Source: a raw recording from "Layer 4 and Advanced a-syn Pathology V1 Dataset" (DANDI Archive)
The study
Alpha-synuclein preformed fibrils, which seed Lewy-like aggregates, were injected into mouse primary visual cortex (V1), and neuronal calcium was imaged there in vivo, in layer 4 (3-6 months after injection) and, in other mice, at an advanced stage of pathology.

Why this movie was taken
It is one of many recordings made to follow V1 activity after injection, not chosen for what it shows. This is a live Scnn1a-Cre:GCaMP8s mouse at 5 months; the file does not say whether it got fibrils or was a control. Two-photon imaging of GCaMP8s, targeted mainly to layer 4 excitatory neurons; it brightens when they fire and does not label aggregates. The run is labelled DG, read as drifting gratings; stimulus times are not stored. Left: fluorescence. Right: dF/F in the same field against each pixel's 30th percentile in the clip, 0% (black) to +120% (white); fine speckle is noise, embossed edges are tissue motion. The clip covers 0 to 59.6 s of a longer run: 150 frames, 0.4 s apart, each averaging 4 raw frames (10 Hz), so fast events are blurred. Frames were rigidly aligned and smoothed; bleaching was not corrected. Spatial scale and depth not recorded; the picture may be rotated or mirrored.

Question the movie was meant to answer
Which neurons in this field change in calcium signal during the visual stimulation run, when, how strongly, and are the changes shared or separate between cells?

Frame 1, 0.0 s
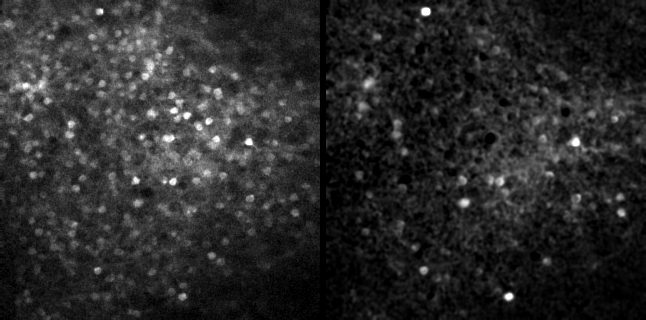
This is a living sheet of mouse visual cortex, mostly layer 4 excitatory neurons, whose small round somata are packed closely in the field. In V1 generally, these cells receive thalamic input from the eye pathway, excite one another and layer 2/3, and are restrained by local inhibitory neurons. Spikes open voltage-gated calcium channels, and calcium binding brightens GCaMP8s; the signal then fades as calcium is pumped out. Gratings should drive cells according to orientation, direction and receptive-field position, so the run probes who responds and whether they respond together. Synuclein aggregates could disturb this, but this mouse's treatment is unknown and aggregates are unlabelled.

At the start, activity is sparse and distributed. Roughly a dozen or two somata stand clearly above their own baseline, a few near the top of the scale, while most neighbours stay near baseline. Diffuse dF/F around the central active cells probably reflects calcium in dendrites and axons. Several neurons bright in raw fluorescence show little dF/F, so their brightness may reflect expression or sustained calcium. A few soma-sized black discs mark cells below their 30th percentile; these are probably quiet now but more active later, though a focus shift could contribute. One frame cannot tie any of this to a stimulus.

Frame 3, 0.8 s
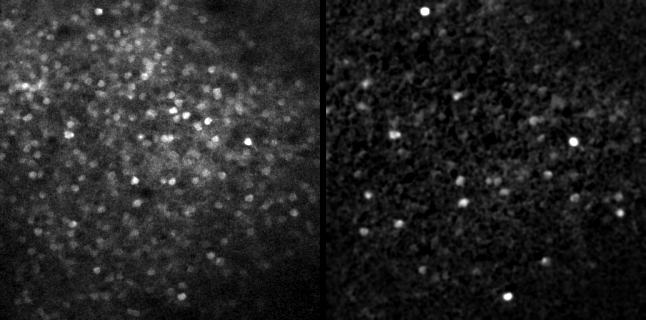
The network is swapping members rather than rising or falling together. Over 0.8 s, four or five neurons, mostly on the left side and one near the upper centre, brighten from near or modestly above baseline. They probably fired new spikes, with some already rising at 0.4 s. Meanwhile, a central pair next to the diffuse patch and a cell low on the left fade, as expected when firing slows and calcium is cleared. The brightest few somata stay near the top of the scale, so they are probably still firing or clearing a large calcium load.

The diffuse signal around the central and right-hand cells sinks over the same interval, as does a thin process, probably a dendrite, beside the brightest right-hand neuron. Shared neuropil input is therefore probably declining, although a slight focus shift could contribute. Focus alone would not easily explain neurons changing in opposite directions. Whether a grating began or ended here cannot be told.

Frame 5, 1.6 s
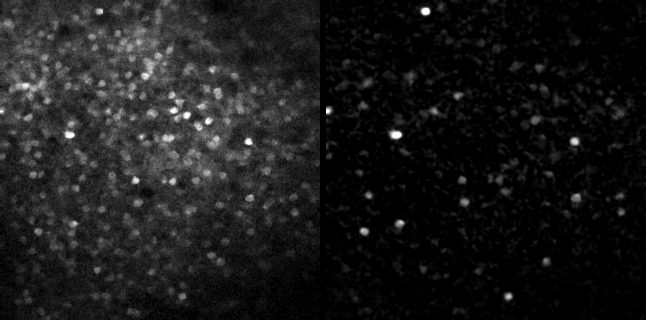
A few neurons fire anew while many of the earlier responders decay, so activity is still being handed between cells. A neuron in the left half climbs to the top of the dF/F scale, and one at the left edge lights up by 1.2 s and strengthens further, probably through repeated spikes. Another, left of the upper centre, flares at 1.2 s but has lost about half of its signal by 1.6 s, which suggests a brief burst followed by calcium clearance. The lowest bright neuron and several central cells fade, while the topmost stays near the limit of the scale.

Between 1.2 and 1.6 s the fluorescence of the whole field falls by about 12%. The pattern of cells hardly changes across this step, so a shared loss of neuropil calcium is more likely than a focus shift. Neuropil blurs into each soma, so part of the simultaneous somatic dimming need not be that cell's own spiking; the left-edge rise against it is the firmer evidence for separate activity.

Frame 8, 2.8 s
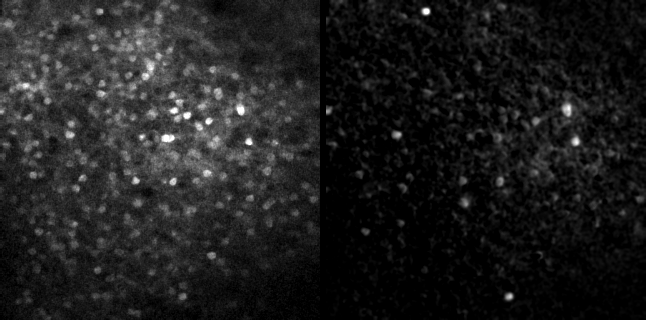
This patch of cortex first quiets as earlier responders clear calcium, then part of it is recruited abruptly. The left-hand neuron that peaked near 1.6 s dims stepwise to 2.8 s, and several lower cells decline with it, as expected when spiking slows. Between 2.4 and 2.8 s a right-hand neuron jumps from near baseline to close to the top of the scale, which points to a fresh burst. Its equally active neighbour was already bright and simply holds, so the two share activity now but did not start together.

With that burst, diffuse dF/F rises around the central and right-hand cells while the lower left stays dark. Local dendrites and axons probably received a shared input, perhaps visually driven, though a focus shift could contribute. A central pair brightens strongly in raw fluorescence yet shows little dF/F, so it is probably returning to a high usual level, meaning that dF/F understates frequently active cells.

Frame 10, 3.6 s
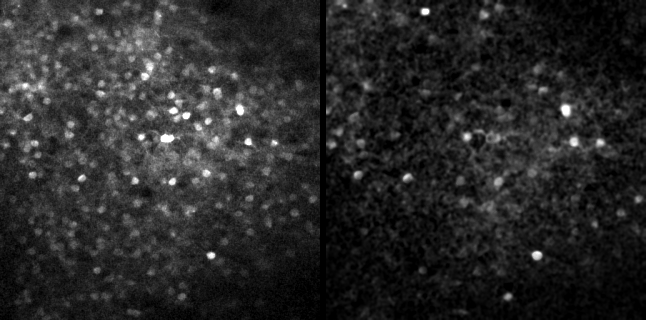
The network recruits a new, scattered set of neurons while some earlier responders clear calcium. A cell beside the active right-hand pair rises by 3.2 s and brightens further by 3.6 s. Two well-separated cells on the left begin by 3.2 s and strengthen. A lower neuron is weak at 3.2 s and near the top of the scale at 3.6 s, when a small central cell also lights up; both probably fired bursts. The left-hand responder has meanwhile nearly reached baseline, and the topmost cell holds.

Diffuse dF/F, first strongest on the right, is raised across most of the field by 3.6 s, so widespread neuropil input may be growing. Slight soma shifts leave focus as a contributor, but it would not easily explain such strong, selective rises. An upper central cell falls below its usual level; a separate dark disc beside the bright central pair, rimmed by signal, could be an unlabelled cell body outlined by active processes. The near-simultaneous onsets suggest partly shared drive.

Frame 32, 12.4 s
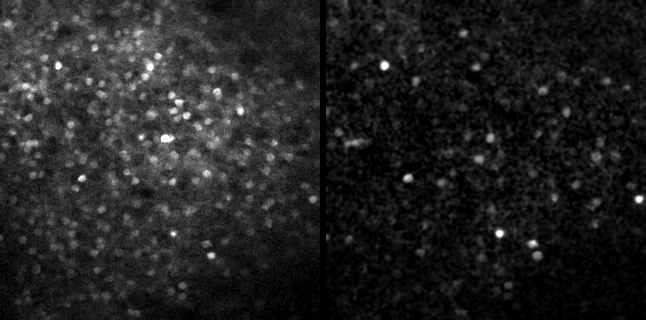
The cortex passes through successive shared swells while its active set changes. Field-wide dF/F peaks at 4.0 s, sinks to a low at 6.0 s, swells again at 7.6-8.4 s and, after a dip at 9.2-9.6 s, more weakly from 11.2 s. The 3.6 s responders on the right and the topmost cell lose most of their signal, so their firing probably slowed and calcium was cleared.

Many cells fire with the swells. By 8.0 s an upper left neuron reaches the top of the scale, while a right-edge neuron, a cell beside the former right-hand pair and one left-hand neuron strengthen with it. The upper left neuron decays, then fires anew by 11.2 s, together with a lower central neuron that climbs to the top. A few do not follow: a left-edge neuron brightens at 5.2 s and a lower right-hand one at 9.2 s, as the field signal falls. One member of the usually bright central pair exceeds its own baseline from 11.2 s.

Swells about four seconds apart suggest a repeated common drive, possibly successive gratings. That each one engages partly different cells suggests selective responses, unproven without stimulus times.

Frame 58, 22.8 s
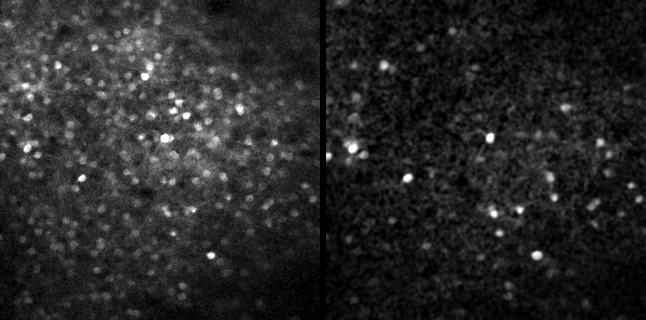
The cortex falls almost silent and is then recruited three times, each time with a partly different set. All the strong cells of 12.4 s fade into a deep field-wide low at 14.4 s, when hardly a soma stands out, so shared input and firing probably both dropped. The pattern of cells does not change, which argues against a focus shift.

Recruitment follows at 15.6-16.8 s, mainly on the right and including the right-edge neuron again, and at 19.2-20.4 s, when the upper left neuron fires anew beside many right-hand and lower cells. A right-of-centre neuron peaks at 20.8-21.6 s. After a shallower low at 21.6 s, by 22.4 s a left-edge neuron jumps to the top of the scale and its neighbour rises more weakly. A member of the usually bright central pair climbs well above its high baseline, with fine processes, probably dendrites, beside it, while the persistent left-hand and lower right-hand neurons strengthen.

The swells again come roughly four seconds apart and several cells take part in more than one, so common input returning regularly, perhaps visual, is likely. A left-edge and a lower right-hand neuron peak between swells, near 18 s, so some firing is separate.

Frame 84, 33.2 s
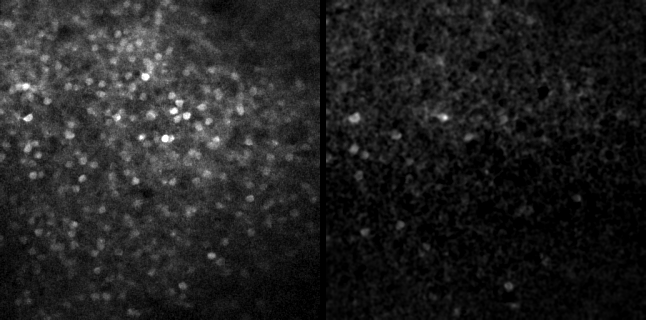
The cortex lets one active set fade, recruits another, and then enters a quiet phase. Most of the cells strong at 22.8 s decay into a field-wide low near 25.2 s. A new swell at 26-28.4 s then brings both members of a left-edge pair to the top of the scale, one of them from near silence, along with a lower left neuron and, more briefly, cells at the centre and right. The pair holds for about two seconds, probably through repeated spikes.

By 29.6-30.8 s nearly the whole field sits at or below baseline, with the left-edge pair and one central neuron among the few exceptions. From 31.2 s diffuse dF/F returns, but few somata brighten strongly. A neuron just left of the usually bright central pair strengthens by 32.0-32.4 s while a pair member weakens, suggesting separate firing. At 33.2 s a left-of-centre neuron lights up abruptly, probably in a fresh burst.

The quiet phase may reflect weaker shared input or lower arousal; recovery argues against bleaching alone. The upper half recovers more than the lower, which could be regional input or tissue tilt.

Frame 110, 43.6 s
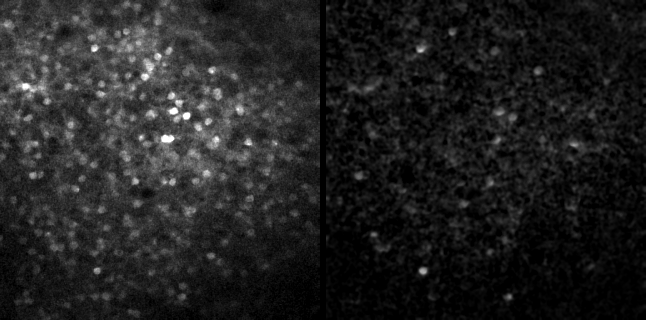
The cortex stays quiet at first, with only weak swells, and is then strongly recruited in a new place. After a low near 34.8 s, the field signal rises modestly to 37.2 s with few somata beyond the neuron left of the central pair and a left-edge cell, both strongest near 36 s. A lower left neuron begins at 37.6 s and reaches the top of the scale by 39.2 s. At 39.6-40.4 s two more lower left neurons join it near the top, amid raised field-wide dF/F. The tissue visibly shifts at 38.4-38.8 s, so a changed focal plane may add to some of these rises.

The three then fade together but unequally: the lowest stays clearest, and another is nearly gone by 43.6 s. A decline over seconds outlasts GCaMP8s's usual decay after isolated spikes, so firing probably tapered rather than stopped. Diffuse dF/F nearly vanishes at 41.6-42.8 s and returns by 43.6 s, while an upper left neuron and several scattered cells on the right brighten, probably with new bursts. The cell pattern stays steady through this low, so falling and returning input is the likelier cause, though slight movement at 43.2 s embosses cell edges.

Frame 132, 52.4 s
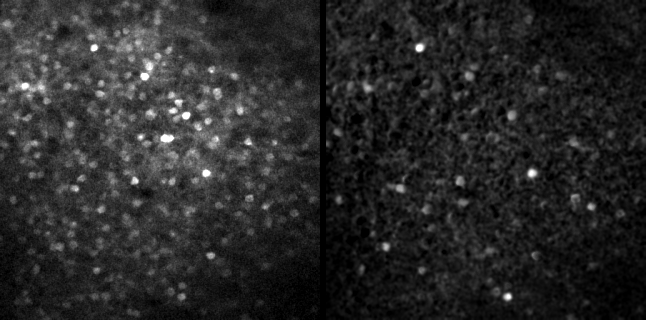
The cortex keeps one dominant sustained responder and recruits other cells around it in swells. The upper left neuron, which was brightening at 43.6 s, climbs to about 100% by 45.2 s, dips near 46 s, and is at the top of the scale by 47.2 s, where it largely stays. That is too long for one short burst, so it probably keeps firing. At 47.2-47.6 s many central, right-hand and lower cells brighten with the whole field, then drop sharply at 48.0 s. An upper central neuron stays moderately raised afterwards.

Field-wide dF/F nearly vanishes at 45.6-46.0 and again at 50.0 s, yet the upper left cell stays active and a lower neuron, weak at 48.8 s, strengthens through the second low. Their firing is therefore not simply tied to the neuropil signal. Cell edges are embossed at 49.2-49.6 s, but the cell pattern is steady at 50.0 s itself, so movement explains little of that low.

A right-of-centre neuron jumps from weak at 50.4 s to near the top at 50.8 s, probably a burst, and scattered left and right neurons join by 51.6 s, before diffuse dF/F peaks at 52.4 s. Such clustered onsets suggest shared input, but the unequal strengths and durations suggest cell-specific drive.

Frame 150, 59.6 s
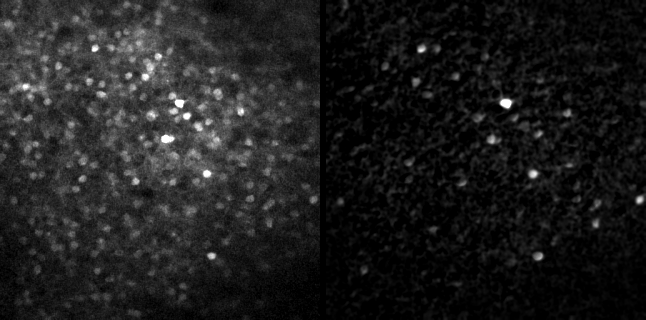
The cortex lets one active set fade, recruits two more in turn, and ends the clip during the second. A lower right-hand neuron bursts at 52.8 s and decays, and by 54.0 s the whole field is near baseline. From 54.8 s activity returns, strongest at 55.6-56.4 s: both members of the usually bright central pair rise above their high baseline and several scattered cells on the left and right flare. The upper left neuron, weaker now, gains an active neighbour that peaks at 56.4 s and then decays, so adjacent cells follow separate courses. The lowest responder from 52.4 s is almost lost by 56.0 s.

Field-wide dF/F collapses again by 57.6-58.4 s. The cell pattern hardly changes, so falling neuropil input is likelier than a focus shift, though small movements emboss some somata. At 58.8 s a central neuron jumps from weak to near the top of the scale and strengthens, probably in a sustained burst; a thin process, probably its dendrite, shows beside it. The right-of-centre neuron rises again, and right-edge and lower right neurons join. The two recruitments start about four seconds apart, as a repeated common drive would produce. Without stimulus times, a grating response remains unproven.

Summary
Layer 4 excitatory neurons in V1 work as a sparse, changing population. Spikes admit calcium, GCaMP8s brightens, and the signal fades as calcium is cleared. A few neurons at a time rise far above baseline while most stay quiet, and membership keeps changing. The topmost neuron dominates from 0 s to about 4 s, and a right-hand neuron bursts by 2.8 s. By 12.4 s an upper left, a right-edge and a lower central neuron lead. A left-edge neuron jumps at 22.4 s and is joined by its neighbour near 27 s, three lower left neurons peak near 40 s, a different upper left neuron is active from about 44 s, and a central neuron bursts from 58.8 s.

A field-wide rise and fall paces these events, with a period close to 4.0 s. Lows fall near 2, 6, 9.6, 14.4, 17.6, 21.6, 25.2, 30.4, 34.8, 38.4, 42, 46, 50, 54 and 58 s, and recruitment usually follows each. The cell pattern is as similar between low and high as between successive lows, so focus shifts explain little of it; the one clear tissue shift is at 38.4-38.8 s. Strong responses almost cease from about 30 to 39 s and recover only partly: about seven somata exceed 60% at a time before, and three or four after.

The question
The movie answers this partly. It shows which neurons change and when: compare 2.8, 12.4, 43.6 and 59.6 s, where the active sets differ widely. The strongest neurons pass the top of the scale (+120%); raw fluorescence puts the topmost near +270% and a lower left one near +200%, while many others rise modestly. Timing is partly shared: about three-quarters of somatic onsets, after neuropil correction, fall in the half of the 4 s cycle when the field signal rises, against one half by chance, although the largest jumps are not clearly locked. Identity and duration are mostly separate: each cycle newly recruits roughly 2 to 16 clear responders, and the kymograph shows left-side cells active in different episodes lasting seconds. The period fits a fixed stimulus cycle such as the 2 s blank plus 2 s grating used in other V1 work (PMC10060165). Without stimulus times that remains an inference, tuning cannot be identified, and nothing here can be attributed to synuclein.

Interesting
1. Neurons re-enter the active set in different company. The right-edge neuron is strong at 12.4 and 59.6 s, a lower left neuron at 0.0 and 43.6 s, and one upper left neuron fires near 8, 11.6, 19.2 and 22.8 s. In the kymograph, one left-edge cell ends near 22 s as its neighbour starts. This could reflect different tuning or local competition. Recurrence is fairly certain, its cause is not. Test: segment cells, then align traces to repeated gratings.

2. The field-wide signal keeps a regular beat of about 4.0 s. The same period dominates four of five other recordings from this dataset, including two other mice, so a shared stimulus schedule is much likelier than arousal or movement. In other V1 work, layer 2/3 neuropil responds to gratings more reliably than single somata do (PMC5519560). The beat is certain, its visual origin probable. Test: align to stimulus times and compare with a blank-screen run, recording pupil and running.

3. A central pair stays bright in raw fluorescence yet often shows little dF/F. It may fire frequently, express more sensor or handle calcium abnormally. The brightness is clear, the cause a guess. Test: pair imaging with targeted electrical recording, and compare fibril-injected and control mice with aggregate staining afterwards.

